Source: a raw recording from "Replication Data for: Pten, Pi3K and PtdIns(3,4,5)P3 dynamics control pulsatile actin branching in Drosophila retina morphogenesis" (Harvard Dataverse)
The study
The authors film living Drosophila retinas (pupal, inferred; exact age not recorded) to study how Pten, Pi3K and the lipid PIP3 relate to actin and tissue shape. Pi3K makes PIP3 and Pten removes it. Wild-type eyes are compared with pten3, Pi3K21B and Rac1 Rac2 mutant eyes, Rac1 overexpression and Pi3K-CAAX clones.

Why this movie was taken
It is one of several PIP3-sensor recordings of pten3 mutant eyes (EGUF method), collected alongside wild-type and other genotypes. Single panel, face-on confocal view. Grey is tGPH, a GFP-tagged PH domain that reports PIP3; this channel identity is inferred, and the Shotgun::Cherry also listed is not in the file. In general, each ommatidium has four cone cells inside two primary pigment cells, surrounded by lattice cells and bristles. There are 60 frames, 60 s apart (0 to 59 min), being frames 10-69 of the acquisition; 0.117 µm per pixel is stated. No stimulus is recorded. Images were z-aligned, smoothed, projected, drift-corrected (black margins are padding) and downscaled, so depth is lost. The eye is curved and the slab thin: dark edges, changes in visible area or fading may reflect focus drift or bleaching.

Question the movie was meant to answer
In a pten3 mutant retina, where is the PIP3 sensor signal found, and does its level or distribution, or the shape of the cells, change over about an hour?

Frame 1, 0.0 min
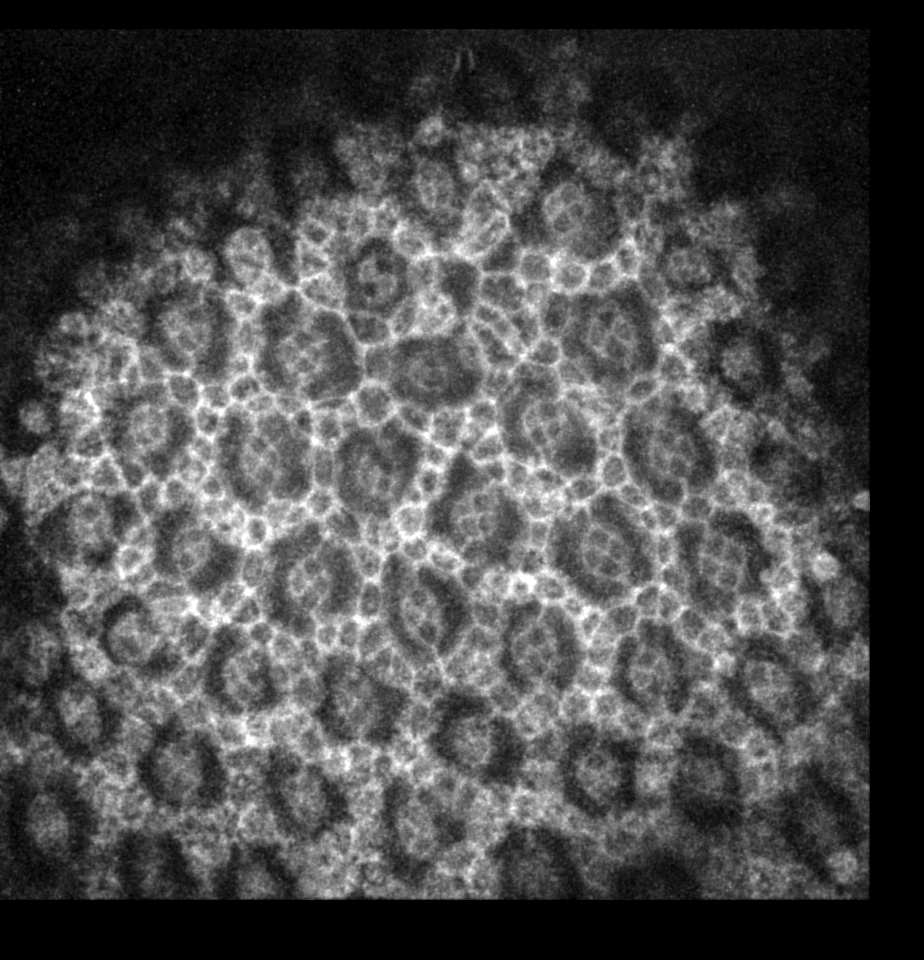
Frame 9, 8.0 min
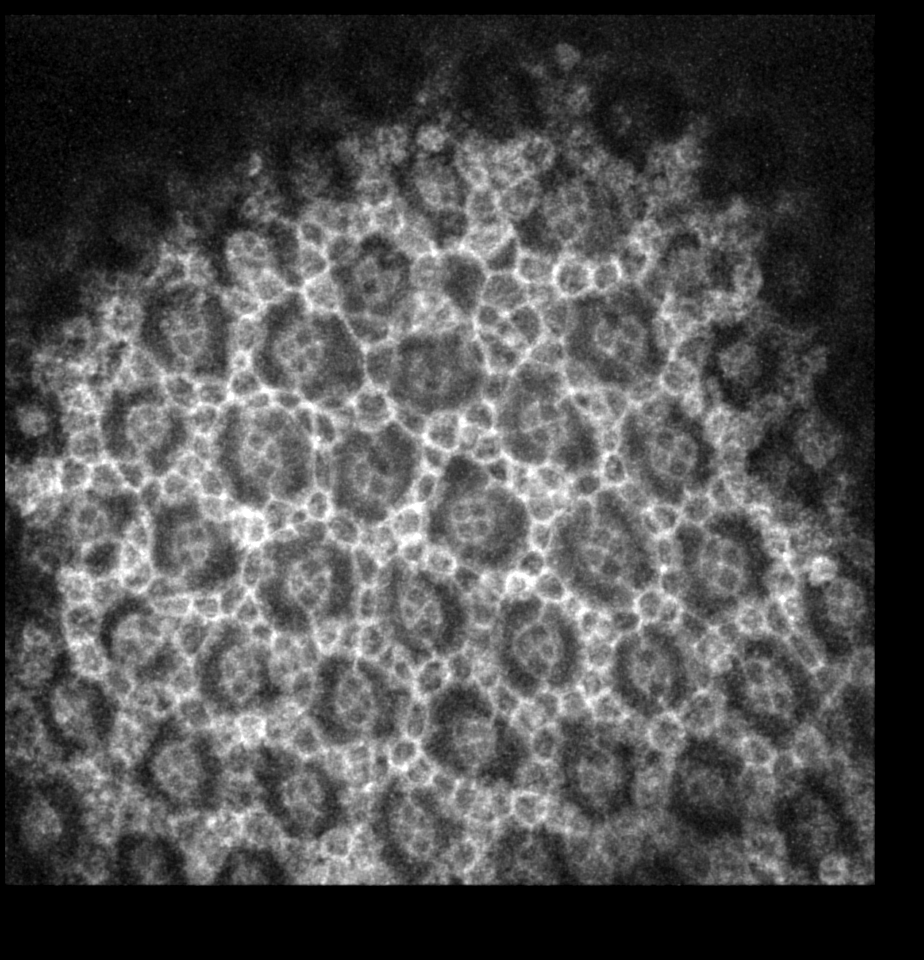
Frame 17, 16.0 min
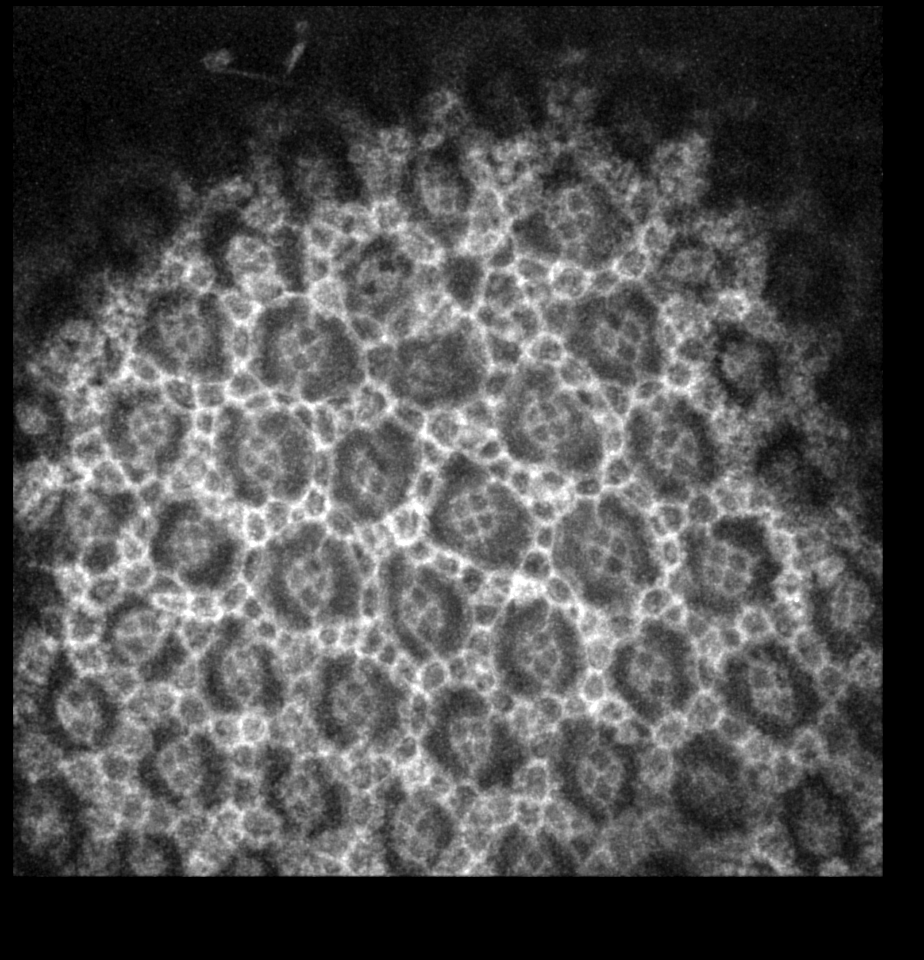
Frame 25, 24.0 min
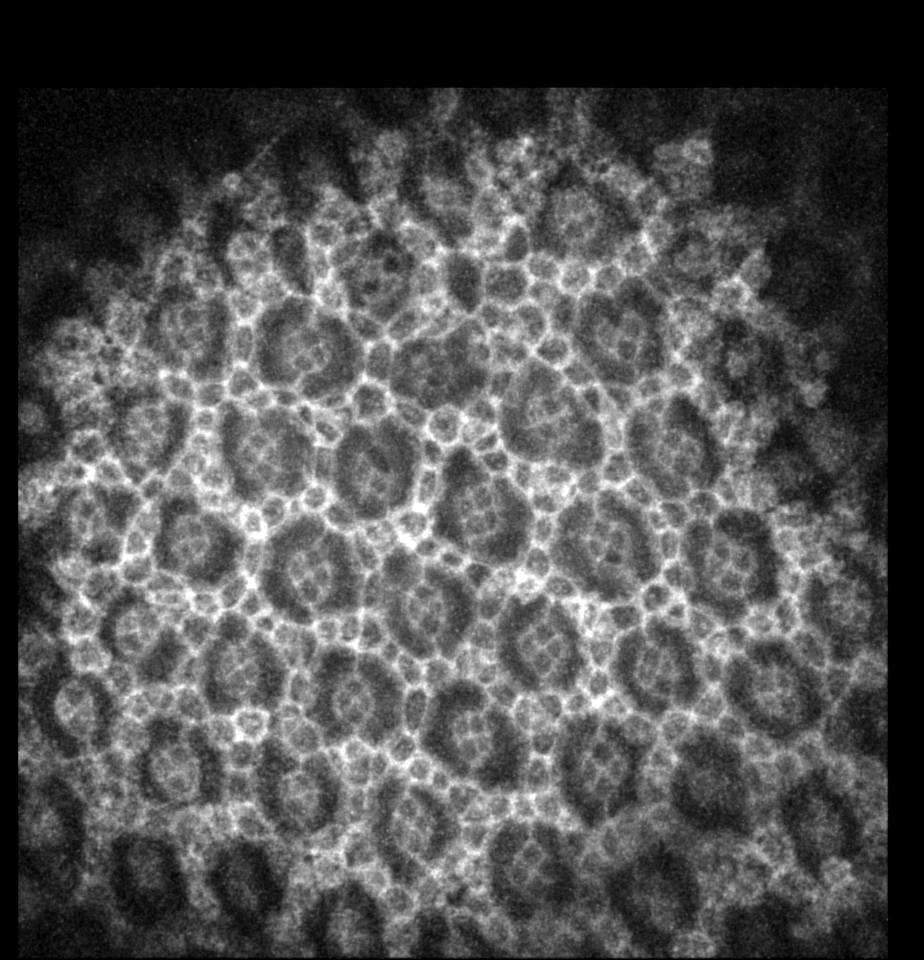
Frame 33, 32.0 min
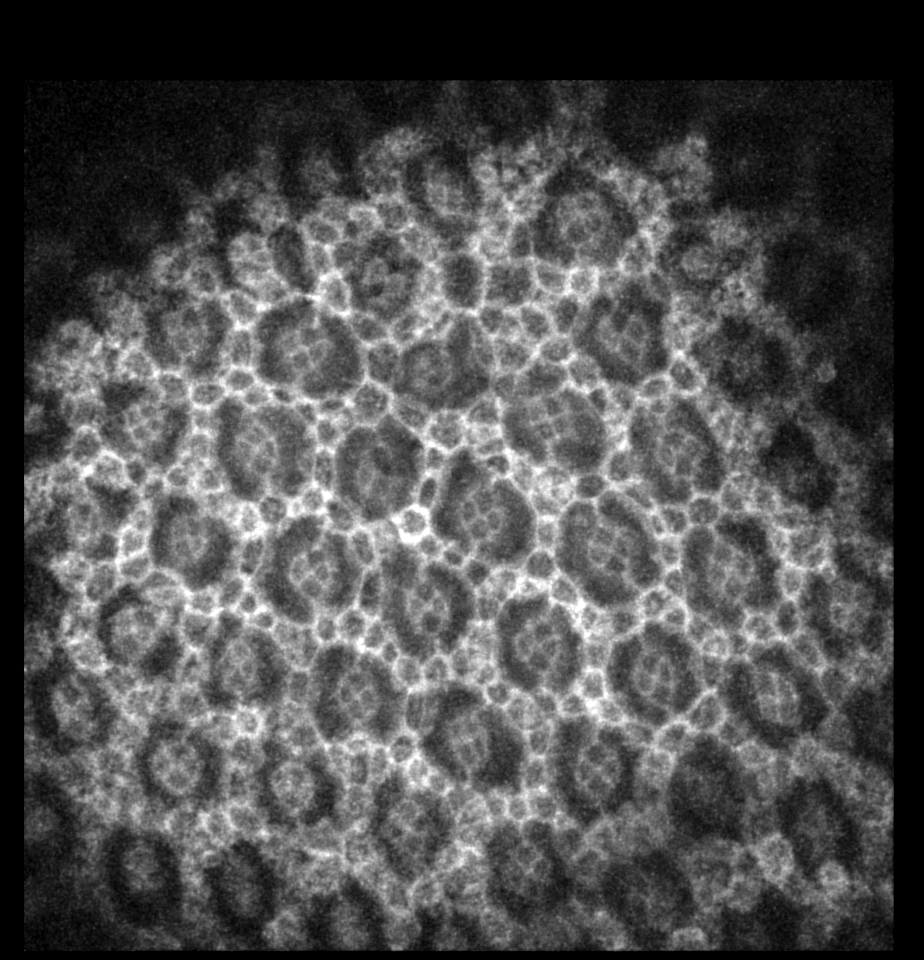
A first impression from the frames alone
Core-to-primary tGPH ranking is opposite to the wild-type recordings compared earlier. The frames show cores brighter than the surrounding primary pigment cells for the whole hour. The summary measured roughly a one-third excess here, the opposite ranking in two wild-type recordings, and a weaker shift in a second pten3 eye. Because this is a within-image ratio, it is less exposed to laser settings. Inference: losing Pten may move sensor to cone-cell membranes or lower it in primary pigment cells. Stage and slab depth could also reverse the ranking.

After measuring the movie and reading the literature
PIP3 sensor brightness order flips without Pten
In three fly eyes lacking Pten, 61 of 62 measured eye units had more PIP3-sensor signal in the central cone-cell group than in the surrounding primary pigment cells, against 1 of 31 in two normal eyes, mostly because the primary cells were dim, but imaging depth and age were not matched and the cause is untested.

What could not be tested comes first. Depth below the apical surface, age and a neutral membrane marker are unavailable for the pten3 eyes, and the EGUF control was not opened. The projection therefore remains a possible source of part of the difference.

The observation holds. Cone-cell cores carry more PIP3 sensor than the primary pigment cells around them in 26 of 26 ommatidia of this eye, 61 of 62 over three pten3 eyes, and 1 of 31 over two wild-type eyes. Median ratios are 1.51, 1.34 and 1.29 against 0.68 and 0.88. This eye is stable for an hour, and the order of movies survives changes of background, gamma and ring.

The meaning is narrower than the first reader proposed. Comparing membrane with membrane, cone contacts relative to lattice contacts are 0.70, 0.81 and 0.72 in pten3 and 0.59 and 0.75 in wild type, which overlap. A cone-specific gain is not supported. The ratio that separates the eyes is primary signal to lattice membrane: 0.36-0.42 against 0.71 and 0.69. Discs displaced from the core also exceed their ring in pten3, at 1.26-1.28, so the core excess is partly a property of the whole tissue: membranes bright, broad primary cells dim.

General recruitment of sensor to membranes would produce this. Support comes from a mosaic, where clone and non-clone ommatidia share the image and age. Six of six clone ommatidia have higher core/primary ratios (0.83-0.99) than all 18 outside (0.57-0.80), and cone-ridge signal is nearly doubled. But none of the six reverses, and primary and cone-interior signal rise instead of falling. This is one eye, and clone identity is inferred from RFP. The mechanism in pten3 is untested.

Depth affects the ratio: two of three pten3 eyes show higher values near the imaged edge. Innermost ommatidia still differ, 1.20-1.36 against 0.65 and 0.85, and edge-matched values are 1.46 against 0.71. Edge distance is not absolute depth. Blur between crowded membranes could explain why cone interiors are as bright as primaries in pten3 (0.95-1.15) but not in wild type (0.55, 0.74).

The source paper (Dev. Cell 2024; reference) could not be read, so whether it plots this is unknown. The nearest paper opened shows tGPH following the pathway between membrane and cytoplasm in salivary glands. What is left is a repeatable cell-type pattern in three eyes, of a known kind. It should be checked in pten3 mosaics with a neutral membrane marker and full stacks.

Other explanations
1. Depth and projection (0.5 that it contributes materially). The raw data were z-aligned, smoothed and projected; a projection including more apical membrane or other cone levels could raise the core, and blur between crowded membranes would raise cone and lattice interiors while sparing wide primaries. For: ratio rises toward the imaged edge in two of three pten3 eyes (rho -0.60, -0.65). Against: third eye rho -0.17 and both wild types about -0.24, none significant; innermost-quartile ratios 1.36, 1.20, 1.30 versus 0.65, 0.85; edge-matched 1.46 (n=38) versus 0.71 (n=32). Within-ommatidium drift relative to the edge is weak or inconsistent (rho -0.39 to 0.24). Edge distance does not fix absolute depth, so not excluded.
2. Stage or patterning (0.35). pten3 eyes show many small lattice cells. Spacing overlaps (13.0, 13.5, 14.5 versus 14.4, 11.7 µm), but does not give age.
3. EGUF background or sensor expression per cell type (0.15): untested.
4. Display scaling, gamma, background, bleaching (<0.03): rejected by checks.
5. Wild-type cores missing from the slab (<0.15): E-cadherin is higher in core than ring (1.52, 2.02) while tGPH is lower; this channel is junctional with bright puncta, not neutral. In the mosaic the red channel is RFP and does not test this.

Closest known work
PMC3637499 (opened, passages): nearest opened. Salivary-gland tGPH is at the membrane in wild type, cytoplasmic in lnk mutants and restored by Chico. Same: sensor membrane/cytoplasm balance follows the pathway in Drosophila. Different: no retina, pten mutant or cone/primary comparison in the passages read. Left as new: the core/primary order in retina, 61/62 versus 1/31.
PMC12848579 (opened, keyword passages): apical actin in pupal primary pigment cells; the PIP3/Pten/Pi3K search matched only the reference list, which cites the source paper.
PMC3886913 (abstract only, not opened): Notch and cone/primary cells; no PIP3 in abstract.
PMC8908789, the same group's Sidekick paper: not in the collection.

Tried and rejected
Outer-border tracing worked in pten3 but mostly locked on to the cone/primary border in wild type, so fixed rings were used. Lattice ratios in a check gave impossible values off tissue and were replaced by masked ones. A cone-specific membrane increase was tested and not supported: clone 0.53 versus non-clone 0.55 as well. Time, background, gamma, ring and edge position did not remove the reversal. Ommatidia within an eye are not independent: 3 pten3 eyes versus 2 wild-type eyes allow one-sided p=0.1 at best, or 0.05 if the mosaic's non-clone region counts as a third control.

